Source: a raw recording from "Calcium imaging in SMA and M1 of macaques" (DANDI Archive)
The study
The authors image projection neurons in deep layers of the supplementary motor area (SMA) and primary motor cortex (M1) of four rhesus macaques, at rest or during an arm-reaching task, and ask how activity differs between conditions and whether cells are active in synchrony or in repeating sequences.

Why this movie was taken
It is one of many recordings in that collection, here SMA of awake male macaque U, 4 years old, in a reaching session; reach times are not in the file. A head-mounted one-photon miniscope views the tissue through an implanted gradient-index lens. AAV-delivered GCaMP6f, mainly in projection neurons, brightens as calcium rises with firing. Left: raw fluorescence, mostly out-of-focus glow. Right: same field, dF/F above each pixel's 25th percentile in the clip, spatially band-passed, black 0 to white +1.5%; fine speckle is noise, and tissue movement can outline vessels or steady spots. There are 150 frames, 0.2 s apart (0 to 29.8 s), each averaging two raw frames, with pixels binned 4x4. The excerpt was placed around one randomly chosen event from the authors' table. No motion or bleaching correction; scale not recorded; the view may be rotated or mirrored.

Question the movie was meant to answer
Which SMA neurons, if any, change their calcium signal during the reaching session, when, and how are they related in time?

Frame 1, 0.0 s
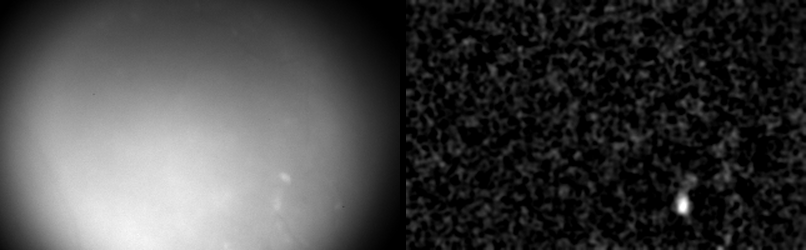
Deep-layer projection neurons of SMA are being imaged here in an awake macaque. These cells send axons out of the local circuit and, from other work, help plan and sequence movement through targets that include M1 and the spinal cord. When one fires, voltage-gated channels admit calcium, GCaMP6f binds it and brightens, and the signal fades over roughly a second or less as calcium is pumped out and the indicator releases it. A burst thus appears as a fast rise and slower decay, while single spikes may be missed. The experiment asks which cells fire during the reaching session and whether they do so together or in order.

At the start, one neuron is already well above its own quiet level: the lower of two neighbouring compact bodies in the raw view saturates the dF/F scale. Its calcium therefore probably rose before the clip began, so the onset is unseen. The upper neighbour, although bright in raw fluorescence, is only faintly raised; it may be weakly active, or picking up scattered light or slight tissue movement. Elsewhere only noise-like speckle appears, so any other labelled neurons are silent, too deep or too dim to detect. Without reach times, this activity cannot be tied to a movement.

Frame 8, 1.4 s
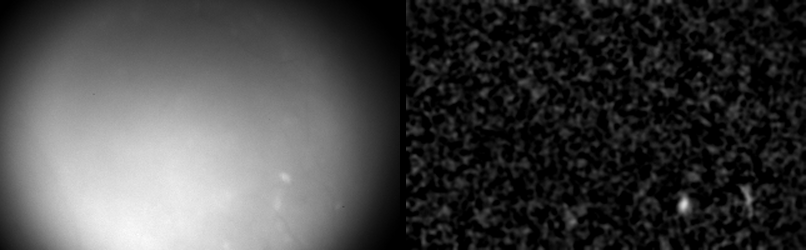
The lower neuron is slowly clearing its calcium. Its signal stays strong for the first few tenths of a second, then falls, and remains clearly above its quiet level at 1.4 s, with no fresh rise. That is slow for GCaMP6f after a single brief burst, so the cell probably loaded a lot of calcium or kept firing at a falling rate. The upper neighbour stays weakly raised throughout, with no onset to mark a burst, so low-rate firing, scattered light and slight movement all remain possible. At 1.4 s a small spot flashes nearer the lower edge, well away from the pair. It could be a brief burst in another neuron, but one frame cannot show that.

A different process appears to the side of this pair. A short streak slides downward along one curved path away from the upper part of the field, and a second follows the same route about 0.8 s later. Repeated one-way travel suggests blood flow: probably gaps between red cells, where less light is absorbed, passing through a small vessel. A calcium wave in a neurite is less likely, since the streak moves on without leaving a decaying trail. I would not count it as a second active neuron.

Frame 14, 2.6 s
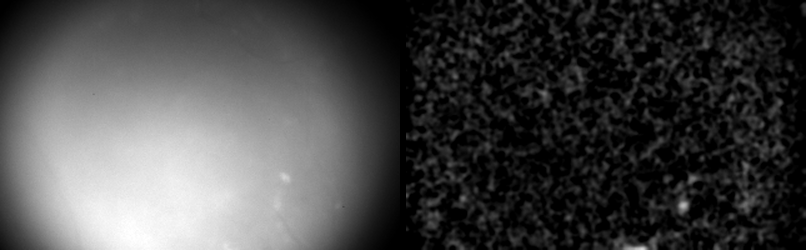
The lower neuron is still clearing calcium. Its signal holds up until about 1.8 s, then weakens unevenly, and at 2.6 s it remains above its quiet level, at roughly half its starting rise. With no clear new rise, a large earlier load or dwindling firing still fits. The upper neighbour keeps its weak signal until about 2.2 s, then nearly fades. Low-rate firing that stops could do this, but its signal never shows a sharp onset. The small spot that flashed near the lower edge at 1.4 s weakens in place and is lost by about 2.0 s. An abrupt rise with a short decay suits a brief burst in a small or out-of-focus neuron, though it is close to noise.

A new signal appears at the lower edge of the field from about 2.2 s and persists to 2.6 s, over a spot already bright in raw fluorescence. It may be a second neuron cut off by the edge. Slight defocus is at least as likely, because vessel outlines become clearer and the field margins change at about the same time. Only faint traces remain on the presumed vessel at 1.8 to 2.0 s, too weak to follow as another passage.

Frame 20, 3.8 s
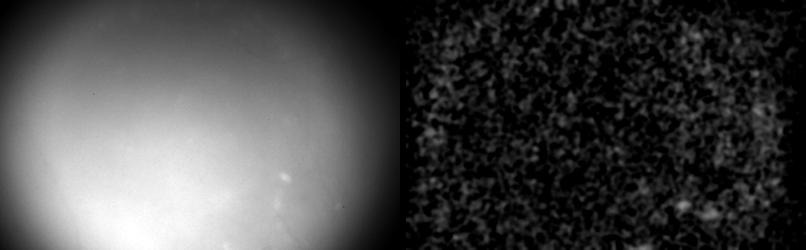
The lower neuron is still carrying the tail of its calcium load. Its signal flickers without a sustained new rise, sinks to its weakest at 3.6 s, and is only slightly stronger at 3.8 s, a change within the noise. Nearly four seconds above its quiet level is long for GCaMP6f after one burst, so continued low-rate firing now looks more likely than slow clearance alone. The upper neighbour shows no clear activity, so its earlier weak signal did not develop into a transient.

The source at the lower edge stays raised until about 3.2 s, then fades. A faster rise and a decay over about a second would suit a brief burst in a second neuron, but the cut-off position keeps a focus change possible.

At 3.8 s a faint, diffuse patch appears beside the lower neuron, at the foot of a slight rise over the last two frames. It may be another cell beginning to fire. The field margins brighten in that same frame and a vessel runs close by, so a small focus change could also contribute, and one clear frame cannot decide between them.

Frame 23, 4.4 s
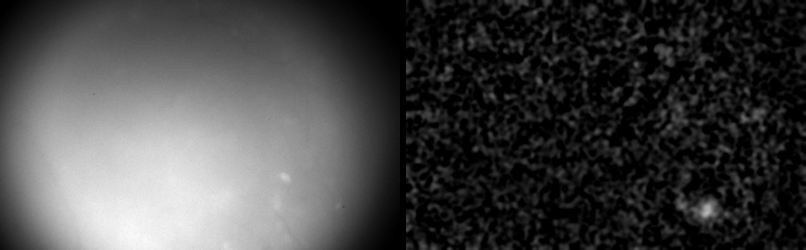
A second neuron is probably becoming active beside the lower one. The faint patch seen there at 3.8 s sharpens into a compact bright spot at 4.0 s, dips at 4.2 s, and is brighter and broader at 4.4 s, staying in place while the field margins quieten. The stepwise rise would suit a few spikes or short bursts adding calcium faster than it is cleared, although the dip is close to noise. No distinct body stands out there in raw fluorescence, so the cell is probably dim at rest or out of focus, which would also explain its soft halo. A vessel runs close by, so a local vascular contribution is not fully excluded.

A separate diffuse patch appears farther up the field at 4.2 s and is barely visible at 4.4 s. It could be the first weak firing of another cell, but it does not yet hold.

The lower neuron meanwhile fades to a weak remnant at 4.4 s, so it and the second neuron do not peak together. The upper neighbour stays quiet, and the edge source, faint at 3.8 s, is no longer distinct. One handover does not establish a sequence.

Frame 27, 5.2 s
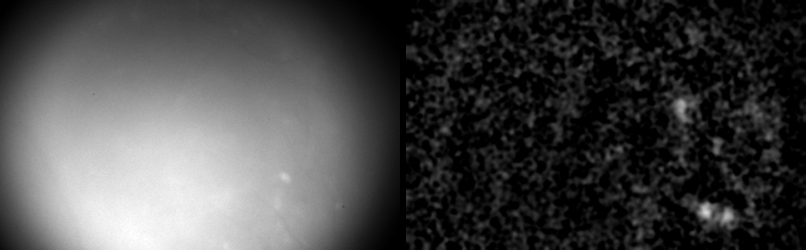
The second neuron is still active or still holding its calcium: its spot brightens at 4.6 s and stays compact and strong through 5.2 s in the same place. That persistence strengthens the case for a real transient, and holding this level for over half a second suggests repeated spiking rather than one brief burst.

A third cell may now be joining it. A separate spot on the side away from the lower neuron is barely there at 4.8 s, patchy at 5.0 s and compact at 5.2 s, while the second neuron's spot does not move, so this is not simply one source drifting. It starts about a second after the second neuron, which argues against a neurite sharing that cell's spikes. Another source farther up the field, glimpsed at 4.2 s, grows from a diffuse trace at 4.6 to 4.8 s into a distinct, elongated patch at 5.2 s, with a fainter one between. Its climb began before the third spot's, so their activity overlaps but does not share one sharp onset; a vessel signal could still contribute. The lower neuron is now near its quiet level, and its upper neighbour stays silent.

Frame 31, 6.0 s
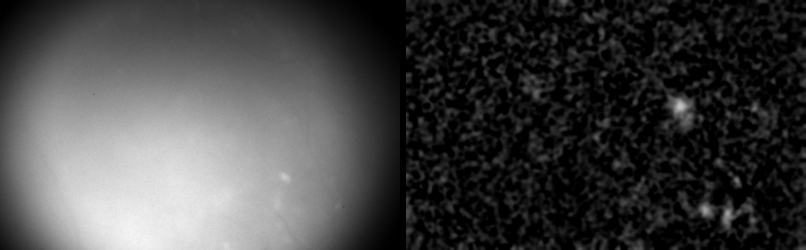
The source farther up the field is probably a neuron building a calcium transient. Its diffuse patch strengthens from 5.2 s and has a brighter core by 6.0 s, while the second neuron and its possible third partner weaken, mainly after 5.4 s. A uniform focus shift would not easily produce these opposite trends. The gradual rise suggests repeated spiking, although its broad, changing outline could include out-of-focus neurites. The paired cells remain above their quiet level and decline roughly together, consistent with overlapping activity but not proof of a shared input. The third's stretched shape at 6.0 s also leaves a vessel contribution possible.

Blood flow again probably explains the moving streak: a line extends along the earlier curved path at 5.6 s, is shorter and farther down at 5.8 s, and leaves only faint traces at 6.0 s. The faint intermediate source I listed among possible co-active signals at 5.2 s lies on this path, so it is more likely vascular than neuronal. The first, lower neuron stays quiet.

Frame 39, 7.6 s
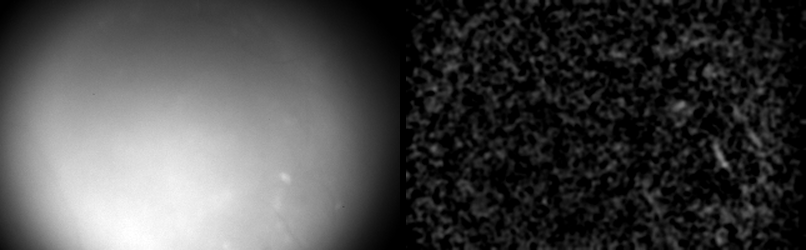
The active neurons are now clearing their calcium, and no strong new transient replaces them. The source farther up the field peaks at about 6.0 to 6.2 s, stays clearly raised through 7.0 s, then drops to a faint remnant by 7.4 to 7.6 s. A gradual rise, a sustained phase and a fade in one place strengthen the case for a neuron that spiked repeatedly and then slowed or stopped. The second neuron fades from a compact spot at 6.2 s to weak, unsteady traces from 6.8 s. Its possible third partner declines less, and at 7.6 s it is still a little above its quiet level. A later start and a slower fade make it more likely to be a cell of its own than a neurite of the second neuron. A weak, diffuse patch on the other side of the lower neuron is clearest at 6.6 s and gone by 7.4 s, too faint to call a transient.

Streaks again advance down the curved path, from 6.6 to 6.8 s and from 7.4 to 7.6 s, as blood flow would. A parallel streak at 7.6 s may mark another vessel, although slight movement could also outline it.

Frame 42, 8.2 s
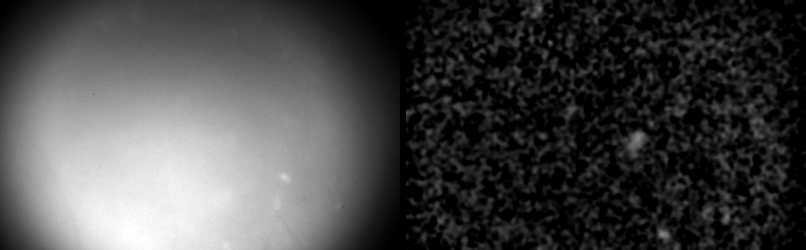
A new neuron may just be starting to fire near the middle of the field. A soft, compact patch appears at 8.2 s, away from all earlier sources, where nothing stood out at 8.0 s. So abrupt a rise fits calcium entry during a burst, and the soft outline with no distinct raw body suggests an out-of-focus cell. A single frame cannot establish a transient: a firing neuron should next show a decay in place. Smaller spots appear at the upper and lower edges in the same frame, so shared firing or a slight focus change are both possible. The lower one lies near the end of a faint elongated trace seen at 8.0 s, so it may be vascular.

The source farther up the field fades almost into noise, and the lower neuron and its upper neighbour stay quiet. The possible third cell keeps a weak signal, as slow clearance or sparse spiking would leave. The streak again moves down its curved path at 7.8 s, then gives way to a diffuse patch at 8.0 s, perhaps where the vessel leaves focus.

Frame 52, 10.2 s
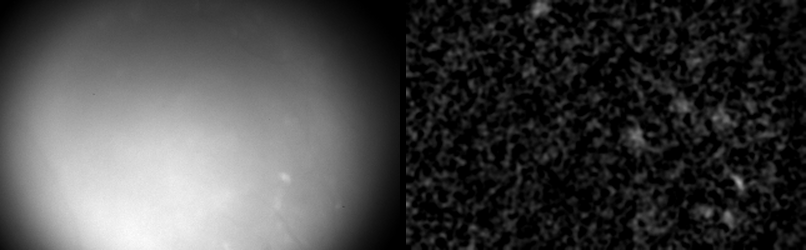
The mid-field neuron did fire. The patch that appeared at 8.2 s strengthens through 8.4 to 8.8 s, then weakens in place but remains raised at 10.2 s. That rise and slower fade support a calcium transient over the movement explanation, and the long tail suggests several spikes or continued low-rate firing.

The source farther up the field, active at 5 to 7 s, now fires again. Its signal re-emerges in the same place by 8.8 s, is clear at 9.2 s and fades by 10.2 s. It restarts roughly half a second after the mid-field cell and overlaps its decay. Because this cell was active before the mid-field cell as well as after it, the two do not follow one simple order.

The possible third cell strengthens again from 9.2 s, with the second neuron's spot faint beside it at 10.2 s. The upper-edge source rises at 9.6 s and peaks near 10.0 s, perhaps a burst in a cut-off neuron. A brief signal near the original lower neuron at 8.4 to 8.6 s is elongated and follows the trace from the lower edge, so it is probably blood flow. A short, slanted streak at 10.2 s looks vascular, while a diffuse patch above it is too new to interpret.

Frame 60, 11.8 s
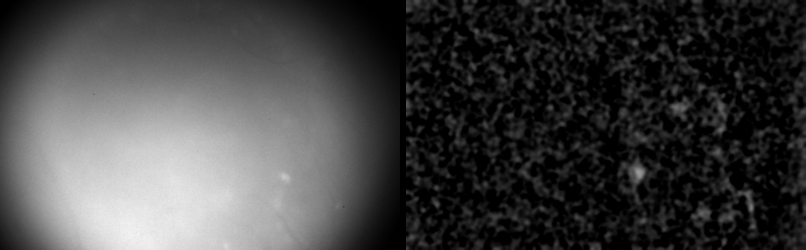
Another neuron is firing below the mid-field cell. Its calcium signal is at most a trace at 11.0 s, clear at 11.2 s, strong at 11.4 to 11.6 s, and more compact but still raised at 11.8 s. Growth in one place over a few tenths of a second suggests a burst or several spikes. The mid-field neuron fades in its own position, and both are visible at 11.2 s, so this is a separate source rather than one cell drifting.

The neuron farther up the field, last bright at 9.2 s, brightens for a third time at 10.8 to 11.0 s, probably from renewed spiking. The diffuse patch beside it strengthens alongside it, then both weaken. That overlap suggests co-activation, with the patch perhaps coming from out-of-focus cells or neurites, though scattered light could link them. The lower cell follows the mid-field cell by about three seconds while the cell farther up keeps returning, so recurring, overlapping activity describes this better than a single ordered pass.

Streaks advance along the vessel at 10.2 to 10.4 s and 11.6 to 11.8 s, again fitting blood flow. The second neuron and its possible partner hold only a weak signal.

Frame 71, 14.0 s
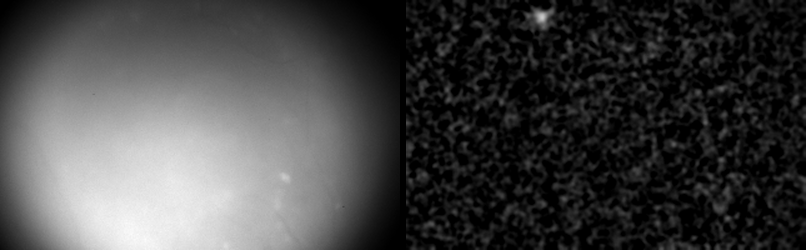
A neuron near the upper edge is now firing. Its signal is absent at 13.2 s, begins at 13.4 s, peaks near 13.8 s and is compact and still strong at 14.0 s, so calcium entered over a few tenths of a second, as a burst or several spikes would produce. It stays in place over a faint raw spot, with no vessel outlines appearing alongside it, so a real transient is more likely than movement. It lies just inside the upper-edge source of 9.6 s, close enough to be a neighbour or the same cell partly hidden by the edge.

Just before it, the small source near the lower edge that flashed at 1.4 s brightens again at 12.8 to 13.0 s and fades within about half a second. A second brief rise at one spot makes a sparsely bursting neuron more likely than noise.

The cell below the mid-field neuron weakens by 12.2 s, holds a modest signal at 12.6 s and then carries a low tail past 13.2 s. A little extra spiking could explain that pause in its decay, but the change is close to noise. The upper-edge neuron starts during this tail, so their signals overlap slightly although their peaks do not; one succession could be chance.

Streaks at 12.8 and 13.2 s again fit blood flow.

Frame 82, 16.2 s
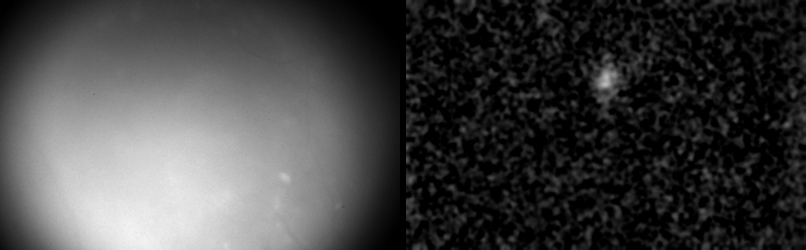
A neuron below and to the side of the upper-edge cell is now building a calcium transient. Only a faint haze is present there at 14.4 s. It becomes a diffuse patch by 14.8 s, falters around 15.4 s, then strengthens into a compact, bright core with a soft halo by 16.2 s. This halting rise would suit sparse spiking followed by a stronger burst. The early haze may come from its out-of-focus neurites or from neighbouring cells, so the moment this cell began firing is uncertain.

The upper-edge neuron clears its calcium meanwhile, shrinking to a small spot by 15.2 s and a faint trace by 16.2 s. A decay in place over about two seconds supports a real transient, and the opposite trends of the two cells argue against a shared focus shift. Their signals overlap, but one is falling as the other rises, so this is not synchronous firing.

A third patch nearby is clear at 15.2 s but largely gone by 15.8 s. Its brevity and elongated shape leave blood flow as likely as a weak burst.

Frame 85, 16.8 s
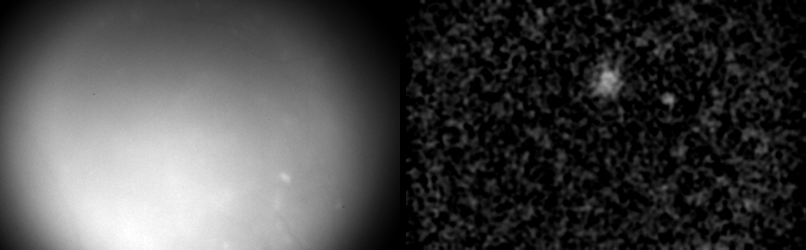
The neuron below and beside the upper-edge cell is holding its calcium high: its core and soft halo stay in place, with little net change from 16.2 to 16.8 s. GCaMP6f bound during one brief burst should have begun to fade over this time, so the cell is probably still spiking fast enough for calcium entry to balance clearance. Its shifting outline from frame to frame is no larger than the noise. The upper-edge neuron is down to a faint, flickering trace, the end of its decay.

A small source off to the side of the active neuron may be starting to rise. It is barely above the speckle at 16.6 s and compact at 16.8 s, which could be the onset of a burst in another cell. Its small size and short history leave vessel signal or noise possible, and only a decay in place would settle it. A slanted patch at 16.4 s is gone by the next frame, too brief for a somatic transient and more likely blood flow.

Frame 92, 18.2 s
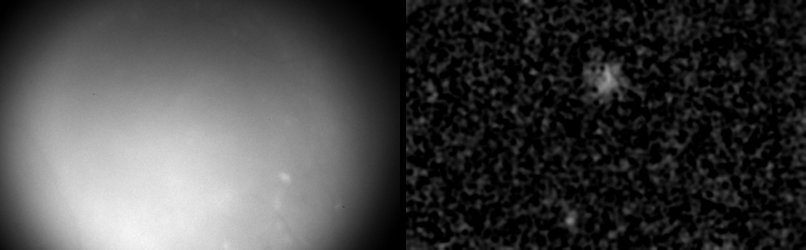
The neuron below and beside the upper-edge cell is still holding its calcium high, now for about two seconds since its core formed. Its signal stays in place and is only slightly softer and dimmer at 18.2 s than at 16.8 s. Continued spiking, perhaps at a slowly falling rate, explains this better than clearance after one burst. A faint band reaches from its halo toward the upper edge at 17.8 to 18.0 s, then is lost. It could be a neurite, but its brief appearance suits blood flow or noise equally well.

The small source beside this neuron weakens in place from 16.8 s and sinks into the speckle by about 18.0 s. An abrupt rise followed by a fade over about a second is what a few spikes in another cell would give, so a small transient is now more likely than a passing vessel signal. The upper-edge neuron brightens weakly at 17.2 s, perhaps from a spike or two, without a sustained rise.

At 18.2 s a compact spot appears near the lower edge, far from the active cell. It lies where brief rises occurred at 1.4 and 13.0 s, so the same sparsely bursting neuron has probably fired again.

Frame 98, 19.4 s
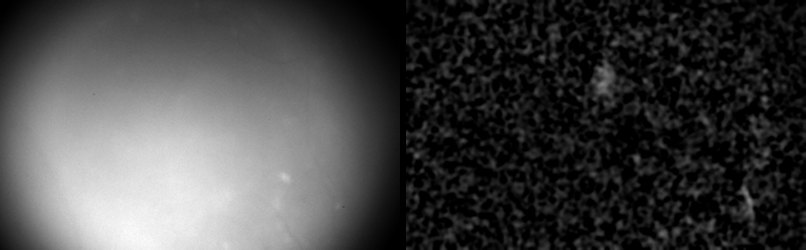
The neuron below and beside the upper-edge cell is now slowly clearing its calcium. Its core and halo dim in place, gradually and with some flicker, and at 19.4 s a soft patch is still clearly raised, more than three seconds after the core formed. GCaMP6f would probably have faded faster had spiking stopped outright at 18.2 s, so the cell more likely keeps firing at a falling rate, although a large calcium load could also stretch the decay.

The small source near the lower edge fades in place, from its peak at 18.2 s to a weak trace at 18.4 s and near noise by 18.8 s. That is a brief transient: a sharp rise, then clearance within about half a second, with no sustained spiking. Now that it has risen and faded at the same spot for a third time, a neuron firing isolated short bursts is more likely than movement or noise, and it does so while the other cell is still in its long decay.

Blood flow again is the best explanation for the streak on the curved path. It emerges faintly at 18.8 s, advances in each following frame, and leaves no decaying trail, unlike the stationary signal of the active neuron.

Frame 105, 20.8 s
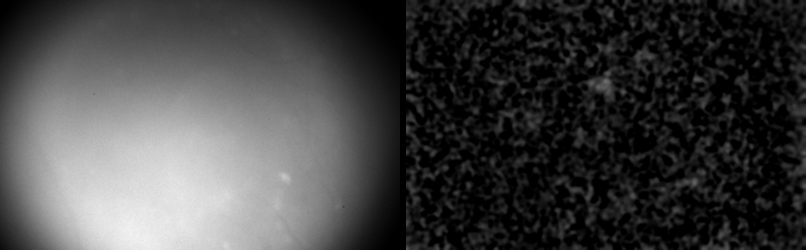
The neuron below and beside the upper-edge cell is still slowly losing calcium. Its soft patch stays in place with little net change through 20.4 s, then shrinks to a smaller, dimmer core by 20.8 s, more than four seconds after that core formed. Spiking at a falling rate, with calcium entry only partly offsetting clearance, still explains this better than passive decay after one burst. A faint patch on its upper side appears at 19.6 to 19.8 s and again at 20.8 s. It could be weak firing in another cell or in the upper-edge neuron, but it barely exceeds the speckle.

No other neuron shows a convincing transient. A compact spot on the curved vessel path at 19.8 s is gone by 20.0 s, faster than GCaMP6f should lose such a signal. It lies near where the streak was at 19.4 s, so another brief passage in the blood flow is more likely than a firing cell.

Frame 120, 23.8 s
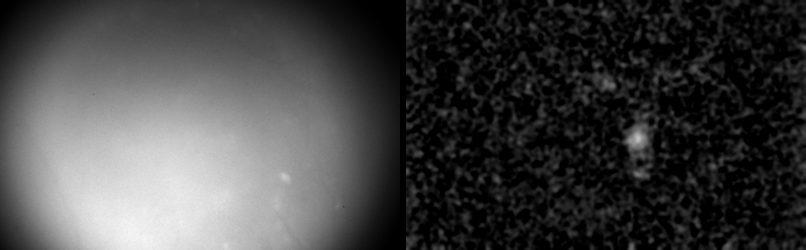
The mid-field neuron that fired at 8.2 s is firing again, more strongly. Its site is silent at 22.8 s, shows a faint spot at 23.2 s and carries a bright core with a soft halo by 23.8 s. Growth in one place over several frames suggests repeated spikes rather than one brief burst. A weaker spot below it stands out at 23.8 s, at the site of the cell that fired at 11.2 s, so that neuron has probably joined in with a smaller burst; the faint band between them could be overlapping halos. These two cells were staggered by about three seconds the first time and by about half a second now.

The neuron below and beside the upper-edge cell fades unevenly, is weakest near 23.2 s and is weakly visible at 23.8 s, as sparse residual spiking would produce. Thus the mid-field cell becomes active late in the other's decay.

The small source near the lower edge gives its fourth brief rise, appearing at 22.2 s, peaking at 22.4 s and fading over the next half second or so. The cut-off source at the lower edge itself brightens at 21.8 and 23.2 s but not between, which suits weak bursts or changes in a nearby vessel.

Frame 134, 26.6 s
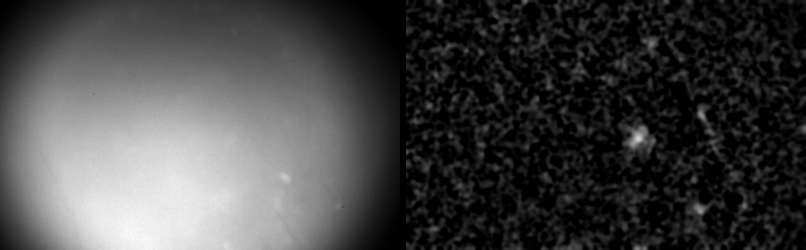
The mid-field neuron reaches the peak of its transient and begins to clear its calcium. Its core climbs to saturation by 24.2 s, peaks near 24.6 s, then dims in place, remaining clearly raised at 26.6 s. A climb lasting over a second, followed by a slow decline, fits spiking sustained through the rise and then slowing, rather than one brief burst. The weaker spot below fades from 23.8 s while the core is still brightening, and falls to near noise by about 25 s. Opposite trends make a neurite or scattered light from the mid-field cell unlikely; a small burst in the cell seen there at 11.2 s fits better. The neuron below and beside the upper-edge cell is hard to see in single frames, but a low signal persists at its site, so its clearance is not complete.

The lower-edge source brightens by 25.2 s and fades by 26.2 s. A long, curved vessel-like line lights up with it while the tissue hardly moves, favouring a change in vessel calibre or blood content over firing. At 26.6 s a streak, probably blood flow, crosses the tissue beside the active neuron. Small spots near the upper edge and beside the original lower cell are too new to interpret.

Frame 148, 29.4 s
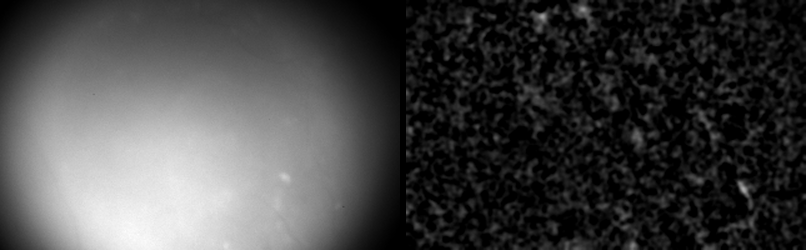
The mid-field neuron is finishing its transient. Its signal dims in place from 26.6 s, with a small, noise-like firming at 28.0 s, and by 29.4 s only a faint trace remains, about five seconds after saturation began. Its rise takes about two and a half seconds to halve, long for GCaMP6f after one burst, so dwindling spiking probably slowed it.

A neuron beside the original lower cell gave a smaller transient. The spot that appeared there abruptly at 26.6 s stays in place and fades over about two seconds, as a burst would.

The upper neighbour of the original pair is weakly raised from 28.0 s and stays so through 29.4 s. Low-rate firing could do this, but so could slight movement of a body this bright at rest.

Blood flow again carries a streak down the vessel from 26.6 to 27.6 s, and another appears at 29.2 to 29.4 s. Two upper-edge spots stand out at 29.4 s. One lies where the upper-edge neuron fired at 13.4 s and rises sharply, so that cell is probably firing again; the other has grown slowly since about 28.2 s. Several cells have now been active more than once, but with changing lags, so no repeating sequence is shown.

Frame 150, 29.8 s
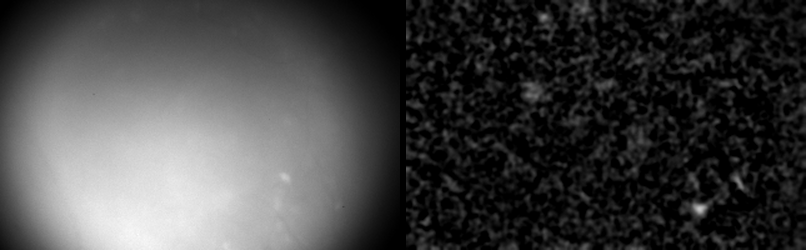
The neuron beside the original lower cell may be firing again just as the recording ends. A compact spot appears there at 29.8 s, with only a weak haze at 29.6 s, at the same place as the transient of 26.6 s and slightly to one side of where the second neuron was active from 4.0 s. A burst could raise calcium this fast, and a return to the same spot supports renewed firing of that cell, but a vessel runs close by and no decay can be followed.

The two upper-edge spots persist at 29.6 s, then weaken, as brief, overlapping firing would. One is at the site of the neuron that fired at 13.4 s. Below them, a diffuse patch strengthens from 29.4 s to the last frame, perhaps from an out-of-focus cell. The upper neighbour of the original pair remains weakly raised. The mid-field neuron sinks almost into noise.

The vessel streak is gone at 29.6 s and reappears slightly upstream at 29.8 s, suggesting a new passage of blood. These late signals overlap, but cannot establish synchrony or a repeating sequence.

